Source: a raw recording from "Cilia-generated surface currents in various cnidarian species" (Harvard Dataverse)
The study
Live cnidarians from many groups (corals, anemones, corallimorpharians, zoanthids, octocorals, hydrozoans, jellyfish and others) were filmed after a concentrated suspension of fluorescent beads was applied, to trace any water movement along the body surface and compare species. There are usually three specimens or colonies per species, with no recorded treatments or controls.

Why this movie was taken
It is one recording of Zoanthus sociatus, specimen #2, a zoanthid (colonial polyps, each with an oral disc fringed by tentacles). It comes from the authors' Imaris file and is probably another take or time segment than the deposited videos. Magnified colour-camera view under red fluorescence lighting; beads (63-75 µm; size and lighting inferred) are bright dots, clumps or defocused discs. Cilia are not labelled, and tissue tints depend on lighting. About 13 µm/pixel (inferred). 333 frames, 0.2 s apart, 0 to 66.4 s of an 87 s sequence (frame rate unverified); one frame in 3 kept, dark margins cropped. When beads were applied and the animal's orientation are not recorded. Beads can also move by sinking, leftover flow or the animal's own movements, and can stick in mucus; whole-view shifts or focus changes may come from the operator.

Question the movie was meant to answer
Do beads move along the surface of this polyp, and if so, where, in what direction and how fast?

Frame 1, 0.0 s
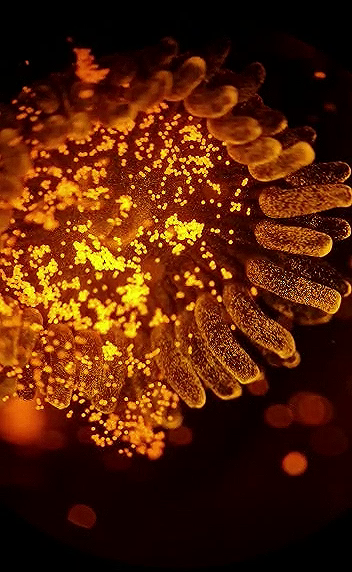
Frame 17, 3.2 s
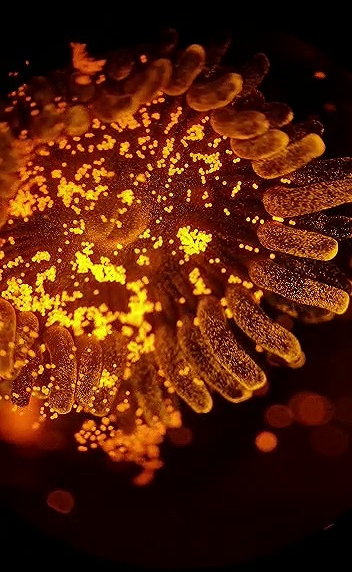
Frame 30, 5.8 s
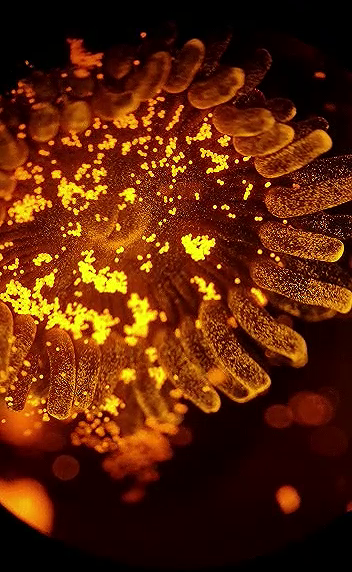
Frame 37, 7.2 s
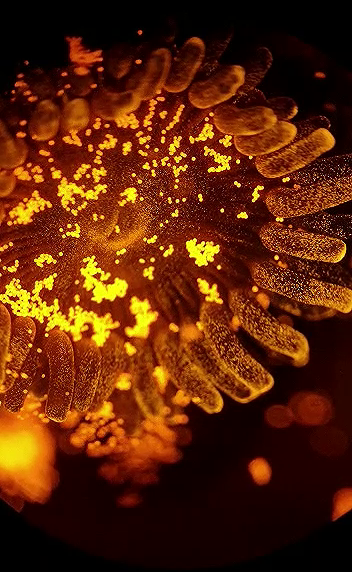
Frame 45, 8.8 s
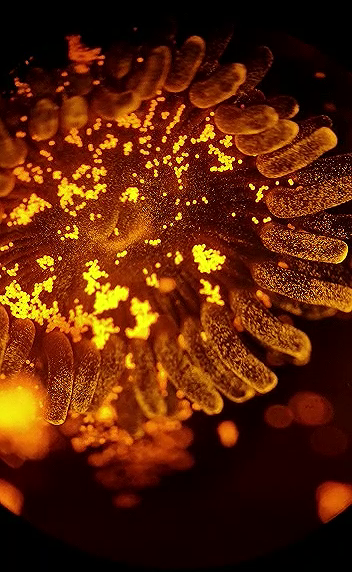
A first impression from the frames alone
Surface layer moves outward in all visible sectors beneath a faster stream that runs inward on one side. Seen: bare tissue opens around the mouth and beads retreat toward the tentacle ring in every visible sector. Defocused particles meanwhile cross the lower tentacles and disc toward the far margin, against the lower-side export. Two of these slow, sharpen past the mouth, settle and then creep outward with the disc beads. Established: cilia and mucus on anthozoan surfaces can clear particles. Inference: a thin outward ciliary layer lies under returning or leftover water, so the polyp re-deposits particles on the disc while cleaning it. This cleaning direction is the main answer to the question.

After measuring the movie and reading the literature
Beads drift in above an outward-sweeping polyp face
Most beads lying on this zoanthid polyp's face creep outward from the mouth, while a few blurred beads cross it the other way several to tens of times faster; two of the three followed came into focus and stopped among the surface beads, and one of these then clearly drifted outward.

The decisive tests, tracking at known heights and stopping the cilia, cannot be run on these flat movies, so the cause stays open.

What is seen is a zoanthid polyp clearing beads from its face. Early on, 85-93% of sharp bead tracks near the mouth move outward, at a median 0.9-1.9 px/s (about 12-24 um/s if the calibration holds). Six of eight directions clear; the left side does not for most of the movie, and one clump hardly moves. Later the outward excess is weak (58-78% of tracks). Tissue on the right and central disc mostly moves the other way from 20 s on, so stretching is a poor explanation there, but the left could not be checked.

Three blurred particles were followed inward. The first came from the lower right at 26-36 px/s, slowed to 5-7 px/s past the mouth, shrank from 10 to 4 px in radius and stopped among the surface beads before the operator refocused. The second also slowed and landed, then drifted outward at 1-2 px/s, but its sharpening overlaps the refocus. The third stayed blurred and never landed. A conspicuous bead pair leaving the mouth was already present, so it is not an example.

Surface beads go mainly outward in all three other movies. Blurred particles move inward in two of them, specimens 1 and 3, but landing followed by outward drift was shown in neither.

The preferred reading is that water swept outward is replaced along the mouth axis, bringing beads with it, and that tilt makes this look like a sideways stream. Three usable tracks in specimen 1 match the tilt direction and slow, then speed up, near the mouth; in the main movie only one of four headings falls within the expected range. Against it, inflow was about 30, then 25, then 4.5 px/s in successive particles, which suits a dying leftover current, and two particles in specimen 1 simply drift past. That current, with sinking beads, is a strong rival. Sinking alone is unlikely, given the authors' limit of about 0.17 mm/s.

The source paper already classes Zoanthus flow as mainly away from the mouth and mentions opposite domains on large discs. Recirculation over ciliated cnidarians is known from Porites and black corals. What remains new is modest: in this polyp, particles crossing the face above an outward layer can join it.

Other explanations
1) Leftover or room current above the disc, with sinking beads dropping into the surface layer (about 35%). For: few particles; speed falls over time from A to B to E; p3 and p4 drift past blurred; similar side in each movie showing it could be the set-up; animals were acclimated with a water current. Against: authors say imaging began after the water settled; A and B stop near the mouth; E still moves at about 60 s. Not excluded.
2) Sinking alone (under 5%). For: bead material is denser than seawater and beads are released 1-5 mm above the animal. Against: A moves at about 0.45 mm/s across the image against a stated sinking limit of 1 cm/min, about 0.17 mm/s; however, clumps sink faster and the scale is unverified. It does not by itself explain the outward motion.
3) Tissue stretching makes the clearing (about 5% on right and lower disc). Against: tissue there mostly moves the other way in f100-280. Not excluded on the left or in the first seconds.
4) Beads sliding downhill explain the outward motion (about 10%). For: clearing is fastest on the lower and right sides and nearly absent on the left. Against: upper octants 270 and 315 also go outward.
5) Focus change: excluded for A; it contributes to B, and possibly to specimens 1 and 3, where focus was not separately measured.

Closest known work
Nearest: PMC13111671 (opened, read in part). Same deposit and species, same main outward direction. Left as new: only the separate, faster inward particles over the disc, two of which joined the surface beads; the paper's towards/away domains may already include such tracks.
PMC13319206 (opened, passages): black coral ciliary flow goes up to the mouth, then sideways to the tentacles, with vortices seen by micro-PIV. Same: outflow from mouth to tentacles with recirculation. Differs: animal and approach direction.
PMC7200650 (opened, passages): Porites vortices with water moving to and from tissue, parallel flow when cilia are arrested. Same: ciliary recirculation. Differs: species, and 200-500 um vortices; it has the cilia-arrest control missing here.
Not opened: Yonge, and Lewis & Price, cited in PMC13111671 for currents towards or away from the mouth.

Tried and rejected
Template tracking lost A at the mouth, B backwards onto a static clump, clump C in the static pile, and seed D on static discs; replaced by soft-disc fits and hand readings. Radial profiles of bright pixels mix tentacles with beads and were dropped. The first track set included tissue specks and showed octant 180 only 34% outward; the filtered set still shows that sector not clearing. The group-spread test in specimen 1 failed: spread fell from 74 to 65 px because most of the 33-51 detections were tissue. The apparent spreading of that group is by eye only. Specimen-1 p0 before f235 sits on static tissue and p2's radius jumps. The first version's statement that the same thing happens in both other animals is withdrawn: landing and turning back was not shown there.
Could viewing or sampling produce it? Yes in part: a single flat projection can turn inflow along a tilted axis into a sideways stream, or hide a truly sideways one, and cannot give height. Frame skipping is unlikely to create A or B (steps up to about 7 px, radius 7-10 px for most of the path). Excerpts of 66 of 87 s and 39-50 s elsewhere cannot show long persistence.

